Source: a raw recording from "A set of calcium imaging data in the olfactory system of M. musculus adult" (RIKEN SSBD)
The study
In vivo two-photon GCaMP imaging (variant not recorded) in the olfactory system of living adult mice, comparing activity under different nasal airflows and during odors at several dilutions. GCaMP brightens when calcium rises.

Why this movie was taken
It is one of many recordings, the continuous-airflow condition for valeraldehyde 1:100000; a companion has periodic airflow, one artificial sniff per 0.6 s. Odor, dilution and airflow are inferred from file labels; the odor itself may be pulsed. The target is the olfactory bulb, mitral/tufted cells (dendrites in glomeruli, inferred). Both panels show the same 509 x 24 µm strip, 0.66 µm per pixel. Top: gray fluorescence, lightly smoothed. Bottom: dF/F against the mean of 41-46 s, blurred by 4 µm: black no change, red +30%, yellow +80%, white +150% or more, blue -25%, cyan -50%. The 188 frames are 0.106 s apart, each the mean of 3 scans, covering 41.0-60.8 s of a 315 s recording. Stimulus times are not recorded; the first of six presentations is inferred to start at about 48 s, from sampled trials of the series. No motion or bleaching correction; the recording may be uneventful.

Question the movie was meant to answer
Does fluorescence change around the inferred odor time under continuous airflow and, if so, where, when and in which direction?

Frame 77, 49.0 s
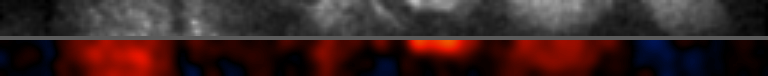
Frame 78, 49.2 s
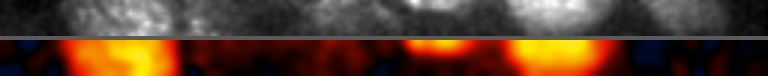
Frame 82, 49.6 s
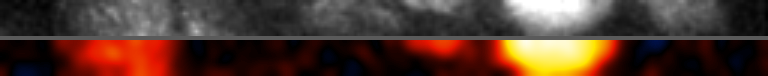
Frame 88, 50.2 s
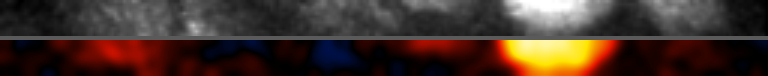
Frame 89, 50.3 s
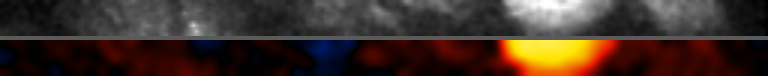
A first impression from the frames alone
One of three co-activated glomeruli stays active for over 11 s while the other two stop within about 1.5 s. Seen: all three start rising together at 49.0 s. Two are at rest by about 50.5 s, while the third reaches 120-150%, falls, and stays raised in weak bursts until the recording ends at 60.8 s. The notes report the same ranking in the companion recording. Established: mitral/tufted cells can be held active by continuing sensory input or by recurrent excitation within a glomerulus, and receptors differ in sensitivity. Inference: because the airflow is shared, the persistence is specific to a receptor channel or to local circuitry, such as odor lingering in the mucosa on a high-affinity receptor or self-sustained tuft excitation. The repeated rises rule out slow calcium clearance as the whole explanation. Such a long tail at very high dilution deserves a closer look.

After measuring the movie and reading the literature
One glomerulus stays bright after its neighbors stop
In a mouse smelling a very dilute odor, three spots in the olfactory bulb lit up together; two faded within about 1.5 seconds while the third took about 10 seconds to fade, in both of the two recordings examined, for a reason these movies cannot show.

What cannot be tested comes first: there are no valve times, no blanks, no sensory-axon images and one presentation per recording, so the cause is open.

What is seen: three glomeruli respond to very dilute valeraldehyde in the same frame of the main movie, 49.05 s. A and B end their first run above threshold at 50.3 s, C at 56.3 s. C falls from about +184% to +60% within 0.75 s, dips to +48%, climbs to +88% at 51.69 s, then fades: 2-s means +69, +43, +28, +28, +23% up to 60.8 s. It is a decay with a time constant of roughly 3-5 s, cut off by the clip. Under periodic airflow C does much the same (+66, +43, +28, +16, +10%). So the tail is in 1 of 3 responding glomeruli, in 2 of 2 recordings.

Several measurements weaken the first wording. The color panel gives about half these amplitudes, and a later baseline lowers the main tail to +15% at the end. In the companion the last 0.9 s has nearly reached baseline (+4.5%). A has a small tail of its own in the main movie (+3 to +6%).

Artefact is unlikely. Movement is under 0.2 um and the two non-responding patches are flat. Averaging, blur and excerpting could change size or hide the end, but could not create a slow tail in one glomerulus.

The mechanism is not shown. The first reader argued that repeated weak bursts exclude slow calcium clearance. Bursts number 6 after and 2 before odor in the main movie, but 11 and 10 in the companion, and one before odor is as large as most later ones. Only the 51.7 s rebound, clear in one movie, is awkward for clearance. Sniff locking in the companion does not decide either: 12.1 to 12.7 points over the whole tail, yet 11.7 to 14.4 in shorter windows.

I favor slowly ending sensory input (about 45%), then slow clearance (25%), recurrent excitation in the tuft (20%) and residual delivered odor (7%).

The source paper was not found. The nearest paper opened, PMC8059884, already reports glomerulus-specific prolonged glutamate input that returns slowly to baseline after odor, and PMC13066794 reports odor information for 10-15 s in mitral/tufted glomeruli. Persistent mitral discharge appears as a cited title not opened. What remains is a repeated example of a known kind, similar under two airflows. Axon imaging with blanks, across the six presentations and dilutions, would separate the explanations.

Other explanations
1. Slow calcium clearance or indicator buffering after the strongest response, plus ordinary spontaneous events: about 25%. For: reproducible smooth decay in the strongest glomerulus; bursts after 53 s are no larger than or close to one before odor (23% at 43.0 s) and do not increase in the companion. Against: the 51.1-51.7 s rebound in the main movie; the dim edge of C peaks like A and B (color +80 against A +83; companion +96 against A +92, B +89) yet has tail-to-evoked area 1.25 and 0.98, against 0.22 for A and -0.70 for B (main), -0.74 and -0.24 (companion). That edge is diluted by background, so this is weak. The reader's claim that repeated rises exclude this rival is not established.
2. Self-sustained excitation within the tuft: about 20%. For: more high-pass fluctuation after odor in the main movie (SD 5.9 to 9.4) and the rebound. Against: in the companion only 8.5 to 9.8 once sniffing is removed. Mitral responses outlasting sensory-axon responses are published at the time scale of one inhalation.
3. Residual odor still delivered in the air and detected only by the most sensitive receptor: about 7%. The modest windowed rise in sniff locking fits it; the similar decay under both airflows neither supports nor excludes it.
4. Motion, focus, bleaching, display or out-of-focus light: about 2%.
5. Coincident spontaneous state change of C: about 1%; same time in 2 of 2 recordings.

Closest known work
Nearest opened: PMC8059884 (opened), glutamate imaging onto mitral/tufted dendrites in mice. Same: glomeruli differ in time course for one odor; some show prolonged increases returning slowly to baseline after offset; odor sorption or clearance is suggested as one influence on dynamics. Differs: glutamate, longer presentations, other odors; the passages read show no 10-s tail at this dilution. Left as new: one calcium example lasting about 10 s, similar under continuous and pulsed airflow.
PMC13066794 (opened): mitral/tufted glomerular calcium in mice; odor information persists 10-15 s after a 1-s odor. Differs: post-odor population pattern is mainly inverted, while C keeps its sign; below-baseline B, and A in the companion, resemble the inverted part.
PMC6597857 (opened, passages): mitral responses can outlast any sensory-axon response after one inhalation.
PMC3610170, PMC8127944, PMC3578271, PMC5890244, PMC9352350 (opened by word search): no comparable tail in the passages returned.
Not opened: Matsumoto 2009 (persistent discharge of mitral cells) and Patterson 2013 (odor afterimage), seen only as cited titles and likely closer precedents; PMC3761593 and PMC6772924 were unavailable.

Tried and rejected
Motion or focus as the cause: shift under 0.2 um; the tail map matches the early evoked map (r = 0.99) but also resting brightness (r = 0.93), so the map alone decides nothing. First sniff-lock and correlation analysis discarded because the filter leaked the evoked peak; redone by segment. 'Sniff-locked amplitude unchanged': withdrawn after the windowed test. More bursts after odor: 6 against 2 in the main movie, 11 against 10 in the companion over a longer window, not established. Bursts shared with A: no (r = 0.02); with B weak (0.22). Bursts at 0.6 s in the main movie: none (0.7 against 1.5 at neighboring frequencies); the same measure finds the companion's sniff rhythm in C (12.1 against 1.6). True peak of C: not measurable from the clipped gray panel. A check failed on a typing error.

Projection, averaging, excerpting: each frame averages 3 scans and the color panel is blurred by 4 um, which cannot make a 10-s tail in one glomerulus. The single narrow plane cuts B and C at the edge. Clipping, display gamma and unsubtracted detector offset change the amplitudes (about twofold between panels), not the presence of the tail. The 20-s excerpt hides how it ends and the other five presentations.

